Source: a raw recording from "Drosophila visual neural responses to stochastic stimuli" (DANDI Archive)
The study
The authors altered ion channel expression in single cell types of the fly's motion-detection circuit to ask how input timing sets the speed tuning of motion detection. T4 (light edges) and T5 (dark edges) are direction-selective neurons; the amacrine cell CT1 is one of the inhibitory inputs to T4.

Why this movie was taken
It is one of many recordings, and by its label (T4T5_GC6f_CT1) a genetic control: CT1 driver, no manipulation. Optic lobe of a living female Drosophila, two-photon imaging (930 nm) of T4 and T5 with GCaMP6f, brighter when calcium rises. Left: fluorescence, fixed contrast. Right: change from baseline (dF/F against each pixel's 25th percentile in the clip; black -42.8%, white +538.1%). The clip covers 0 to 59.69 s, 195 frames about 0.31 s apart, each averaging 4 raw frames, so faster changes are blurred; it is the start of a longer recording (raw frames 1-780 of 12762). Times assume 13 Hz (the series header says 3 Hz, taken to be an error). Visual stimuli were used, but what was shown when is not stored. Frames appear already motion-corrected, which can leave black margins and jumps; one raw frame was moved back. Horizontal stripes or uniform flicker are probably stray stimulus light. Scale not recorded; orientation uncertain.

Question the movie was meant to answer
Does calcium in T4 and T5 neurons change during the session in this control fly, and if so, where and when?

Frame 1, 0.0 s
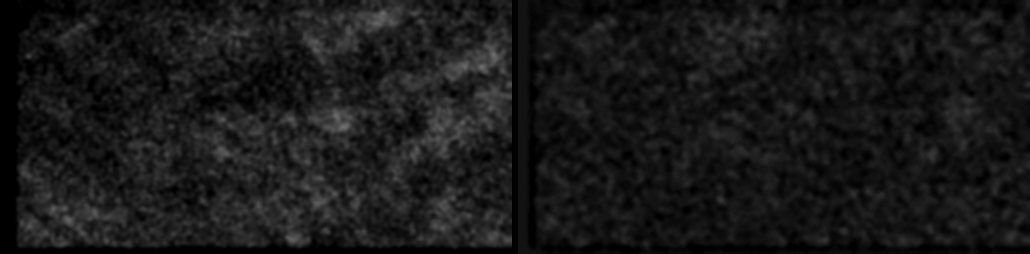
T4 and T5 neurons are where the fly's visual system first becomes direction selective. In other work, T4 dendrites in the medulla compare differently timed, spatially offset excitatory and inhibitory inputs, CT1 among the inhibitory ones, and T5 makes a similar comparison for dark edges in the lobula. Both send axons to the four lobula plate layers, each layer carrying one preferred direction. When motion runs in the preferred direction, the cell depolarizes, voltage-gated channels admit calcium, and GCaMP6f brightens, lagging the voltage by tenths of a second. This control fly carries the CT1 driver without a channel manipulation, so its CT1 timing should be near normal, a reference for asking whether altered input timing shifts speed tuning.

At the start, the T4/T5 processes sit near resting calcium. Their GCaMP6f is dim, a little stronger in diagonal bands and a few small patches that are probably bundles or layers of neurites, though the frame cannot separate T4 from T5 or dendrite from axon. The change from baseline is low and grainy throughout, including the close-up, and its slightly raised patches are within what photon noise could produce. No group of terminals is clearly responding, so either no effective motion is reaching these cells or their responses are too weak to resolve.

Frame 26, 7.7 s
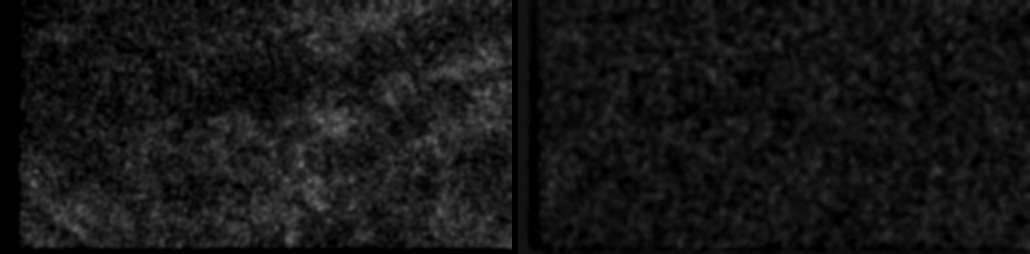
The T4 and T5 neurons stay near resting calcium for these first 7.7 s, with no group of processes showing a rise that stands out from the noise and lasts. The same diagonal bands and central patch remain the strongest GCaMP6f signal, while their change from baseline stays low. That persistence suggests the bands reflect where labelled neurites are dense or the indicator is abundant, rather than where cells are active.

The faintly raised patches at the start do not persist, and the change from baseline is perhaps slightly lower overall by now. This could be a small calcium decline after the laser or display came on, or a little bleaching or focus drift; it is too weak to choose between them.

Quiet cells fit what is known of T4 and T5, which respond little without motion in their preferred direction. Because the stimulus timing is missing, this silence cannot be tied to a blank screen, and responses briefer or weaker than the averaging and noise allow could be missed.

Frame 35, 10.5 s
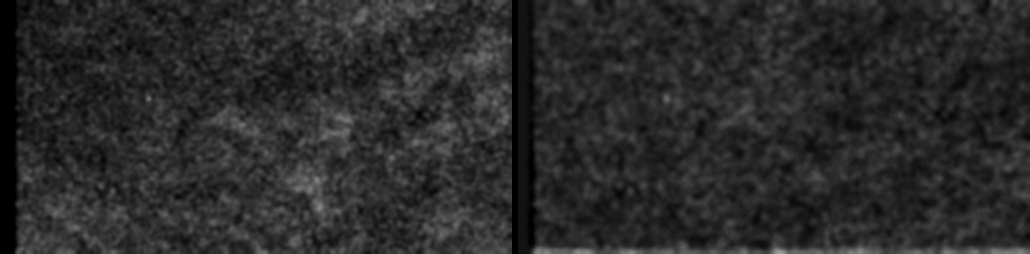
The T4 and T5 neurons show no convincing calcium response here. From about 8.3 s, and faster after 9 s, the change from baseline climbs gradually across nearly the whole field. The dim gaps between the neurite bands gain as much fluorescence as the brightest bands. Calcium entering active T4/T5 terminals should raise GCaMP6f mostly where labelled processes are dense, and in particular layers or columns if the motion has one direction. Such an even, additive rise is more likely stray light from a brightening display, and other control flies in this dataset show a similar rise at the same time. The fly is therefore probably receiving a new stimulus, and the slow climb would suit a bright area growing across the screen rather than a sudden flash.

By 10.5 s a small arched group of processes near the centre stands out slightly, while a band in one corner has faded. The bright margin that appears from 9.5 s shows the tissue position shifting, so the brain probably moved a little, perhaps also in depth, bringing different neurites into focus. A weak local calcium rise in the arch remains possible.

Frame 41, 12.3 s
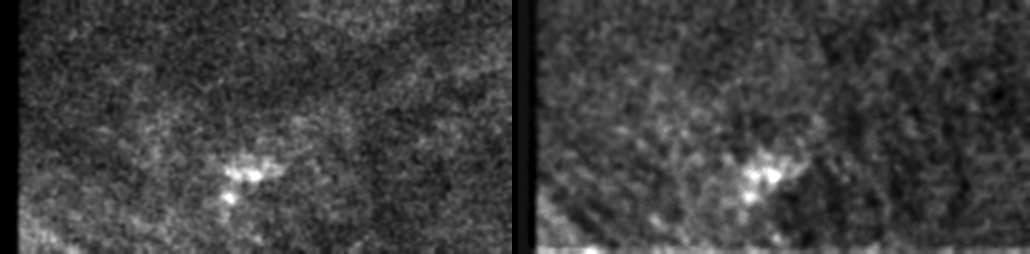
T4 and/or T5 neurons now show the first clear calcium responses of the clip, and the activity passes from one group of processes to the next. A band at one end of the imaged field rises at 11.4 s and strengthens into a V by 11.7 s. A neighbouring looped group lights up at 12.0 s, along with fainter parallel strands. By 12.3 s the strongest rise is in a compact cluster nearer the centre, while the first band has largely faded. The brain shifts slightly from 12.0 s, but the activity travels far more than the tissue does and the far half of the field stays near baseline, so movement is an unlikely cause.

T4 and T5 are arranged retinotopically, so an edge crossing the fly's view would probably recruit neighbouring columns in this order, each group's GCaMP6f decaying within a few tenths of a second. The even background keeps climbing while the activity travels, and other control flies respond at about the same time, so a bright edge sweeping the display and driving T4 is the likeliest cause, though the stimulus record is missing. Dendrites cannot be told from terminals. The faint arch at 10.5 s faded by 11.1 s, before these responses began, so it was probably not part of them.

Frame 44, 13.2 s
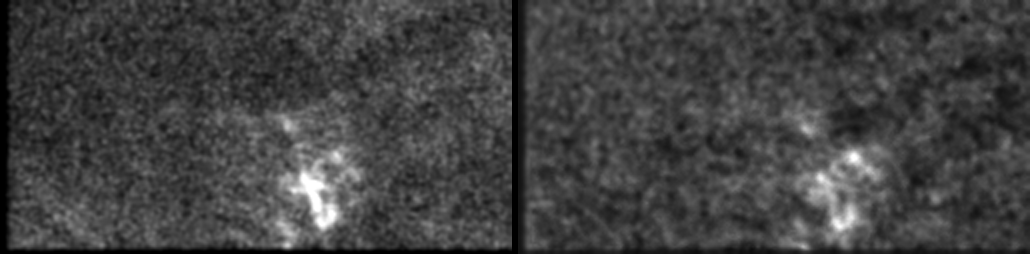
T4 and/or T5 processes keep passing activity on, and the calcium rise has now left the central cluster for a neighbouring group farther from the end of the field where the responses began. The cluster collapses first: by 12.6 s only one bright spot stands out from it, with another near the field border. At 12.9 s a branched group beyond it is weakly active, and by 13.2 s it is strong in both fluorescence and change from baseline, with a smaller separate spot alongside. The margins show some brain movement, but the activity has advanced several times farther than they shifted, and its shape has changed, so movement alone is unlikely to explain it.

This continued order supports an edge or bar recruiting successive retinotopic columns. Each group probably brightens as its preferred-direction input depolarizes it, then fades as calcium is cleared and GCaMP6f releases it. The dip between groups could reflect gaps in which columns this plane samples. With no stimulus record or scale, the advance cannot yet be read as stimulus speed.

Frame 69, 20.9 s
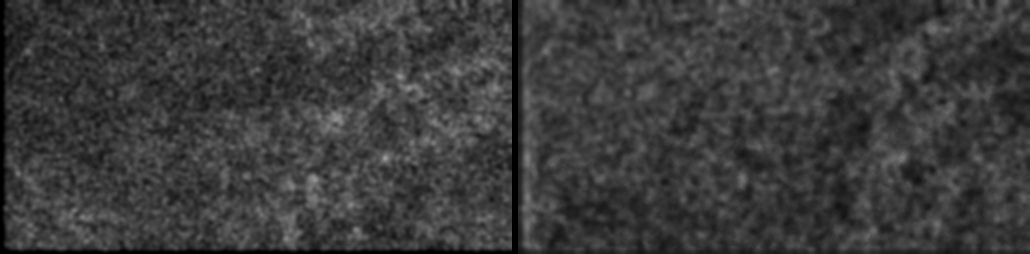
The T4 and/or T5 neurons carry the first wave one step further before it ends, and a weaker response follows later. By 13.8 s the activity has passed from the branched group to a stretch of the diagonal band beyond it, completing a crossing of most of the field. By 14.5 s both have fallen back almost to baseline, as expected once their drive stops, calcium is cleared and GCaMP6f releases it. The even background stops climbing at about the same time, as if the bright edge had finished crossing the display. Only a thin process beside the branched group stays faintly raised until about 17.2 s; this could be residual calcium or a neurite brought into focus by a small brain shift.

At 17.2 s, processes at the far end of the diagonal bands begin to brighten. By 18.5 s they form a branched cluster raised in both fluorescence and change from baseline, though less than the earlier groups; it has largely faded by 19.7 s. The bands stay in place, favouring a local calcium rise.

The delay of several seconds and the steady background make this unlikely to be a simple continuation of the wave. By 20.9 s the neurons are near rest, with only faint, unconvincing patches, and the background has begun to fall.

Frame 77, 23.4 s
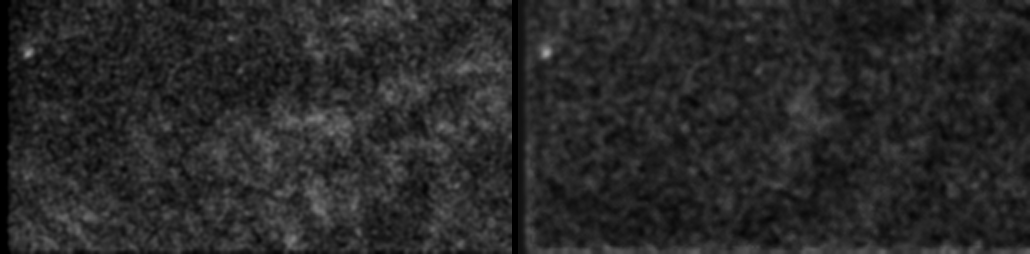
The T4 and T5 neurons stay close to resting calcium for these 2.5 s, with no response like those at 11 to 13 s. The main change is a gradual, nearly even fall in the change from baseline, which also darkens the gaps between neurite bands, so the bands stand out more clearly. Calcium clearance should dim mainly the labelled processes that had been active, so a fall shared by the gaps is more likely a loss of stray display light or diffuse out-of-focus fluorescence. It is the reverse of the rise before 10.5 s and fits that note's stray-light reading.

Against this darker background, a central group of processes is slightly raised at 23.1 and 23.4 s. This could be a weak local calcium rise, but a small focus shift is also possible. A compact spot near the field edge, away from the main bands, appears only at 23.4 s; one frame cannot separate a neurite's calcium transient from a structure moving into the plane.

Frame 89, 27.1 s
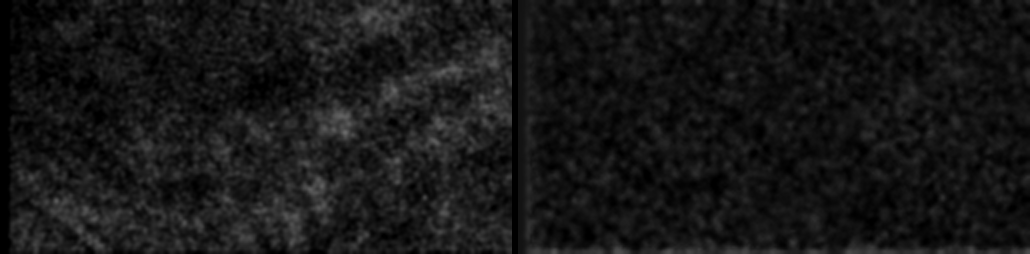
T4 and/or T5 neurons produce a second wave of calcium responses, which crosses most of the field in the same direction as the first. At 24.0 s a branched group near the starting side of the first wave brightens, with a fainter streak near the field border. By 24.6 s the activity has moved inward to a stronger cluster of compact spots, probably individual neurites or terminals. By 25.2 s it has spread to groups farther across, by 25.8 s to a weaker stretch along a diagonal band, and at 26.2 s to a few compact spots at the far end of that band. Each group largely fades within about 0.6 s, and all are near baseline by 26.5 s. The advance far exceeds the brain's small shifts, which supports successive retinotopic recruitment. The isolated spot at 23.4 s, on the starting side, now looks more like an early response.

The route overlaps much of the first wave's, yet the even background falls throughout, gaps included. A dark edge moving the same way and driving T5 would fit, with the first wave a bright edge driving T4. In other work T4 and T5 with the same preferred direction send terminals to the same lobula plate layer (PMC5582866), so the shared route would suit terminals. This is still a guess without the stimulus record.

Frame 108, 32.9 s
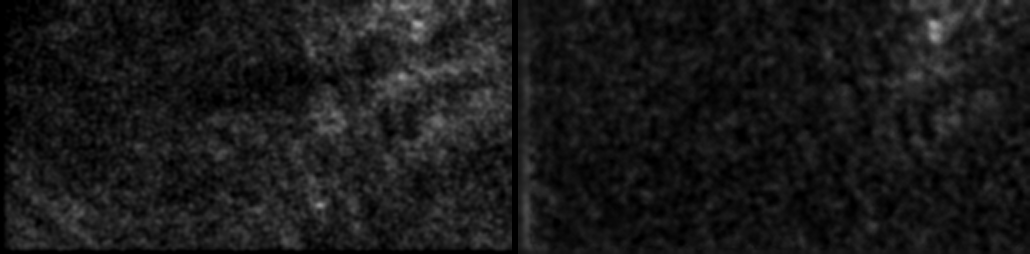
The T4 and T5 neurons rest for about 5 s after the second wave, then at least one group responds again. From 27.1 to 32.0 s the change from baseline stays low and even, with no group rising above the noise. The even background stays low too, so if it tracks display light, the display held steady. Quiet T4/T5 processes under constant light would fit their known preference for motion, though motion in non-preferred directions could leave them just as quiet.

By 32.9 s, a compact pair of spots at the end of the field where the first two waves finished, probably neurites or terminals, has brightened in both fluorescence and change from baseline. Weaker rises appear in the adjoining diagonal band and in patches beyond it, while the opposite half stays near rest. Such a patchy, one-sided rise favours local calcium entry over stray light. The brain has shifted slightly, so focus could contribute, but the spots' rise seems too large for that alone. This may be the start of another retinotopic wave, but its direction is not yet readable.

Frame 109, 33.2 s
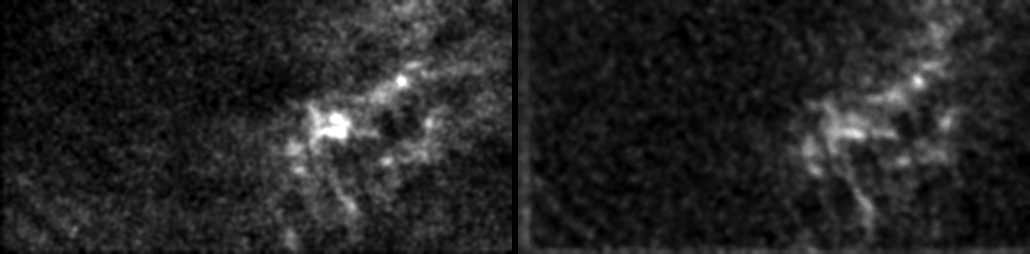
The T4 and/or T5 response has spread inward within one 0.3 s frame, making the rise at 32.9 s the start of a third wave. The first pair of spots has faded, while a stretch of the diagonal band, a central cluster and several smaller groups beside it have brightened together. The cluster is the most fluorescent, but its change from baseline is similar to that of its neighbours, probably because it holds more labelled membrane or indicator rather than responding more strongly.

A thin process running away from the cluster also brightens, probably a neurite whose calcium rises as the cell depolarizes. The far half stays at rest, which argues against stray light. A small brain shift may alter focus, but it would not easily explain so many groups rising while the first pair dims.

This advance runs opposite to the first two waves, entering from the end where they finished. Motion in the reverse direction, driving T4 or T5 cells with the opposite preference, would probably recruit the columns in this order, though two frames cannot establish speed.

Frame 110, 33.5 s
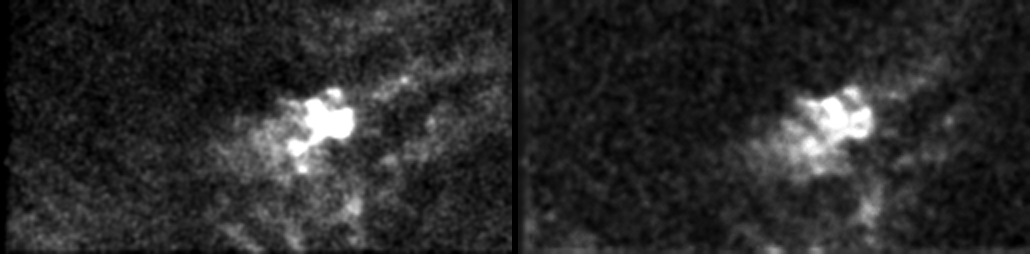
The T4 and/or T5 response reaches its strongest point so far in this wave as activity concentrates in the central cluster. Within one 0.3 s frame its change from baseline climbs to the top of the display range, roughly a sixfold fluorescence in places, while the diagonal band and the groups nearer the edge fade. Unlike at 33.2 s, the cluster now also leads in change from baseline, so strong calcium entry, not just abundant indicator, makes it stand out.

The active region is made of rounded lobes, probably closely packed terminals or dendritic branches of several cells, and a weaker, diffuse rise extends beyond them toward the far side. That rise could be the next columns being recruited, fine neurites too small to resolve, or out-of-focus fluorescence. The thin process is no longer continuous, and the margin shows a small brain shift, so focus may have changed too. Still, the edge-to-centre handover continues, as retinotopic recruitment predicts.

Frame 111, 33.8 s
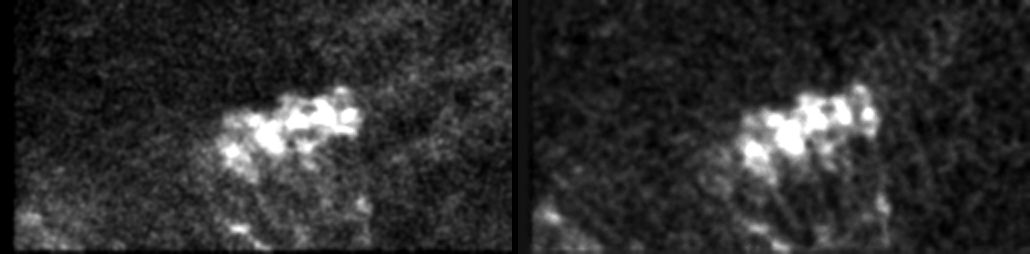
The T4 and/or T5 response spreads from the central cluster into its neighbours on the far side, so a continuous row of processes is now active together. The weak, diffuse rise there at 33.5 s has become distinct lobes with changes from baseline near the top of the display range. This favours the next columns being recruited, among that note's options, although a focus change could have sharpened them. The first cluster has broken into smaller spots, probably as some of its neurites begin to recover, and the diagonal band behind it has faded. The brain shifted again, but the centre of activity advanced about five times farther.

The lobes' spacing suggests side-by-side columnar arbors, and faint thin processes trailing from the row, with brighter spots near the field border, could be their connecting neurites. This is a guess, since dendrites and terminals remain indistinguishable. A separate group in the far corner has also risen, perhaps another layer or neuropil viewing the same motion.

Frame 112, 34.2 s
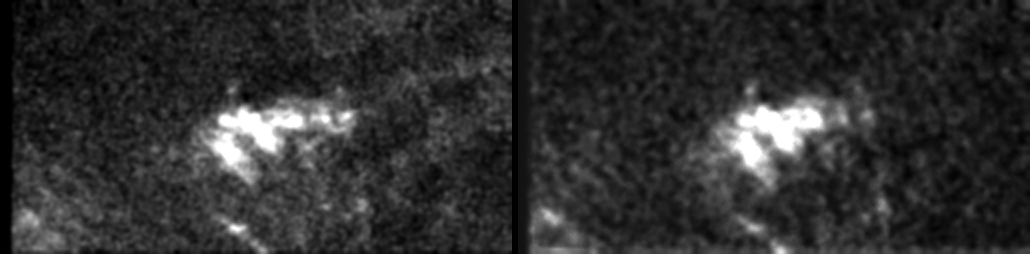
The T4 and/or T5 response keeps shifting toward the far side, but more slowly. The leading edge advances less than half as far as in the frame before, while the far lobes that were only partly active at 33.8 s strengthen and merge into a nearly continuous patch at the top of the display range. The trailing end, where the first cluster lay, has lost more than half of its rise but is still above its surroundings. Trailing columns are probably clearing calcium after their preferred-direction drive ended, as the newer ones accumulate it. Opposite changes at the two ends argue against stray light, and the brain shift is too small to explain them.

The thin process below the trailing end dims with those lobes, whereas the streak near the field border, on the side of the still-active lobes, stays bright. That lends some support to these being connecting neurites, though no continuous link is visible. The far-corner group remains raised but has not grown, so its relation to the wave is unclear.

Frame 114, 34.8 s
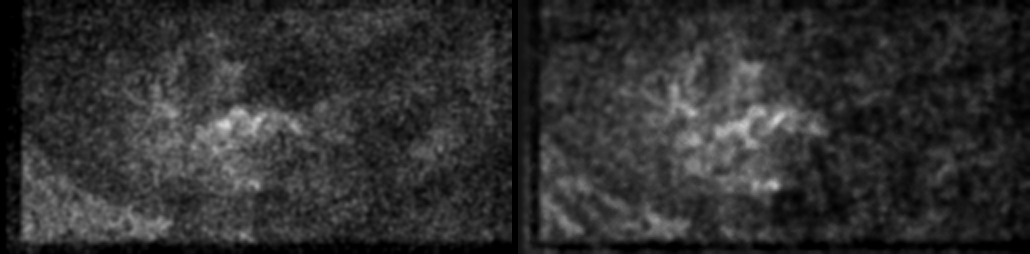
The T4 and/or T5 response in the central row ends abruptly, but brain movement probably explains part of this. At 34.5 s the leading lobes are still strongly active while the trailing ones fade, continuing the handover. By 34.8 s the whole row has dropped to a weak, thin arc. Calcium clearance and GCaMP6f release can dim processes this fast, as in the earlier waves. However, the margins now show a larger, blurred shift, and different fine branches appear beside the row, so the imaging plane has probably moved in depth.

Weak activity now extends beyond the leading edge, which could be the next columns responding or resting neurites brought into focus. In the far corner, parallel strands, probably neurite bundles, brighten at 34.5 s and then blur into a diffuse wedge, with the same ambiguity.

The streak near the field border dimmed by 34.5 s while its supposed lobes stayed bright, weakening the earlier idea that they are connected.

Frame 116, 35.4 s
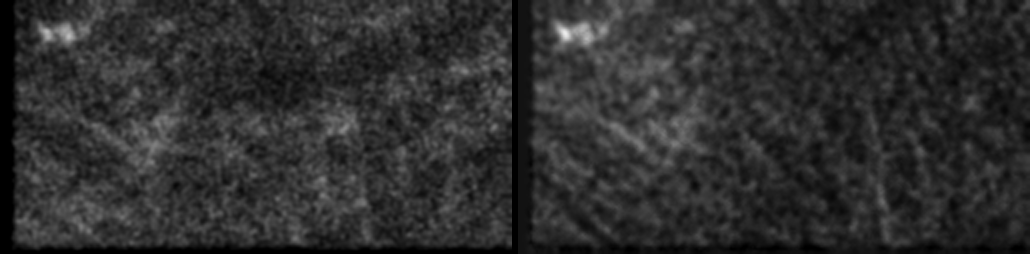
The T4 and/or T5 response leaves the central row and crosses into the region beyond it, ending in one compact group near the field edge. At 35.1 s the row is nearly at baseline, while a broad patch beyond it and several compact spots farther on have risen. By 35.4 s most of these have faded, but the outermost spot has grown into a bright cluster of lobes, probably terminals or dendritic branches, strong in both fluorescence and change from baseline.

This order favours new columns responding, one of the options left open at 34.8 s, with calcium clearing behind them. The tissue is still shifting, so a depth change could contribute, but the cluster's brightness is hard to explain by resting neurites alone. The far-corner wedge faded by 35.1 s, so it remains ambiguous.

Thin straight lines now cross the change-from-baseline image with little matching fluorescence; these are probably fine neurites displaced against each pixel's baseline, rather than active cells.

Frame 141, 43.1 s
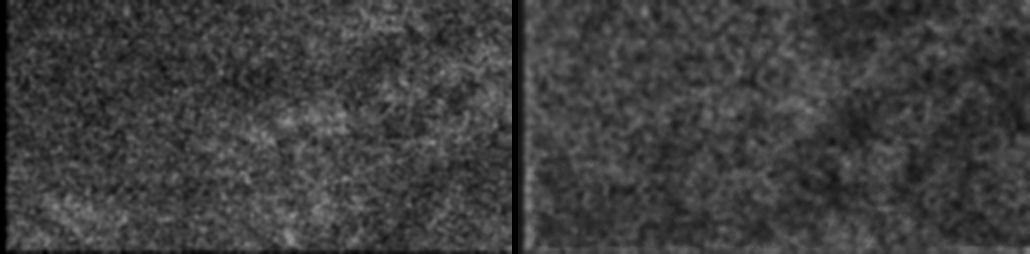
The T4 and T5 neurons return to rest after the third wave and stay there for the remaining 6 to 7 s. The bright outermost cluster is faint by 35.7 s and gone by 36.0 s, consistent with its drive ending, calcium being cleared and GCaMP6f releasing it, although the tissue also shifted. The thin lines vanish too, which fits displaced neurites better than active cells. No group of processes later rises and lasts.

On the side the wave has just crossed, diffuse brightness dips until about 36.3 s, probably as out-of-focus fluorescence from the active groups dies away. On the other side the even background rises without that dip, continuing a climb that began during the wave, and by 36.6 s it is climbing over nearly the whole field; it levels off by about 39.4 s. The dim gaps gain as much fluorescence as the neurite bands, and the central patch, rich in indicator, stays among the lowest in change from baseline. Light added equally everywhere would do this, whereas calcium entry should favour labelled processes. The third wave therefore probably ran during a brightening of the display, like the first, so a bright edge moving the opposite way and driving T4 is likely. The quiet that follows would fit an edge that has left these columns' view, then steady light.

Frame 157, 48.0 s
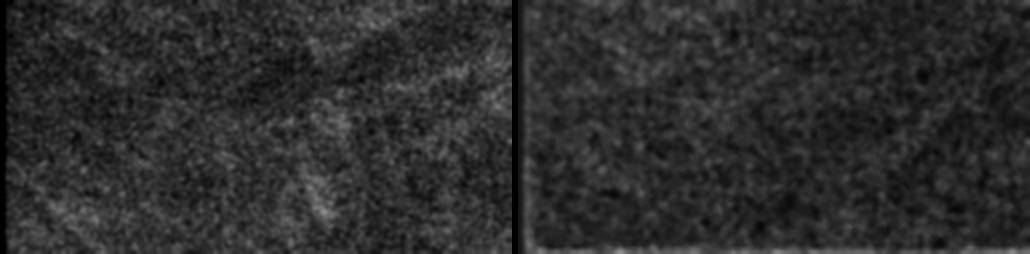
T4 and/or T5 neurons produce a fourth wave of calcium responses after about 9 s of rest. They are still quiet at 44.9 s, apart from a faint central patch near 44.3 s. At 45.2 s a short branched group brightens, and by 45.5 s it is near the top of the change-from-baseline range, with a separate active streak near the field border. By 46.5 s that group is close to baseline and a smaller, compact one farther across is active; by 47.1 s a more diffuse group lies beyond it, and by 47.4 s a chain of bright spots beyond that, still visible at 47.7 s. This ordered advance again favours retinotopic recruitment. It runs in the third wave's direction and partly over its route, opposite to the first two. The brain also shifts, and thin lines at 45.5 s probably mark displaced neurites, but the active groups move much farther.

By 48.0 s the neurons are near rest. The even background, gaps included, began to fall as the wave started and is still falling. A dark edge moving in this direction and driving T5 is therefore likely, as in the second wave, with T4 and T5 of the same preferred direction sharing a lobula plate layer. Other control flies also respond at about 46 to 47 s, which supports a common stimulus, but its record is missing.

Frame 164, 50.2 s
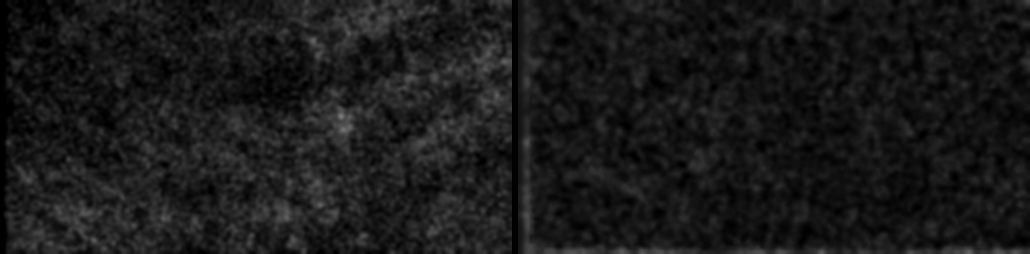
The T4 and T5 neurons return to resting calcium as the fourth wave's last trace disappears, and no new wave follows. The even background keeps falling, mostly by 49.5 s, and the gaps darken along with the neurite bands, so the bands stand out more clearly in fluorescence. As at 23 s, calcium clearance would dim mainly the recently active processes, so fading display light remains the better explanation, with a change in diffuse fluorescence also possible. This is the same slow dimming during which the fourth wave ran. The quiet probably means that a dark edge has passed these columns while it still darkens the rest of the display, rather than that the dimming fails to drive T5.

A small group of processes is weakly raised at 48.3 s and nearly gone by 48.6 s. It lies where the wave's last chain of spots was active, so it is probably residual calcium there. The lower part of the central patch also loses contrast by 50.2 s; a slight focus shift is probable, since it was not visibly responding beforehand.

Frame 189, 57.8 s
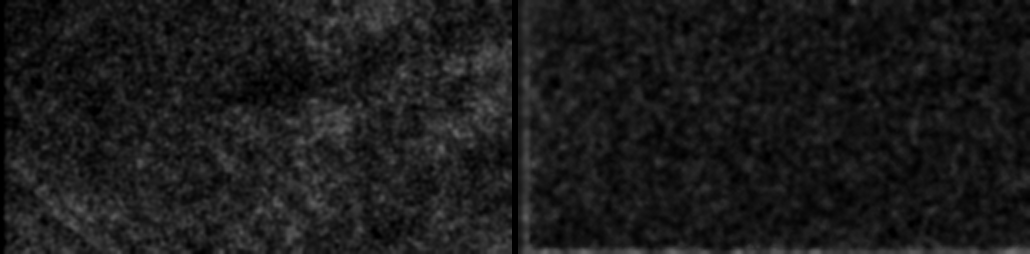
The T4 and T5 neurons stay at rest for these 7.6 s, with no group of processes showing a rise that lasts or passes to a neighbour. A few compact spots near the central patch at 51.4 s are gone by 52.6 s, and faint streaks at 56.6 s coincide with a brain shift, so neither is a convincing calcium response. A single group's response lasting only a few tenths of a second could still have been missed.

The even background reaches its low level by about 51 s and stays there until about 56 s, then rises slightly by 57.8 s, in the gaps as well as the neurite bands. Calcium entry would favour the labelled processes, so the display is probably starting to brighten again, although the rise is small and focus could contribute.

The quiet under a steady low background matches the earlier rests at 27 to 32 s. So far the travelling waves have come only while the background was changing, two as it rose and two as it fell, which fits T4 and T5 being driven by edges in motion rather than by the level of light.

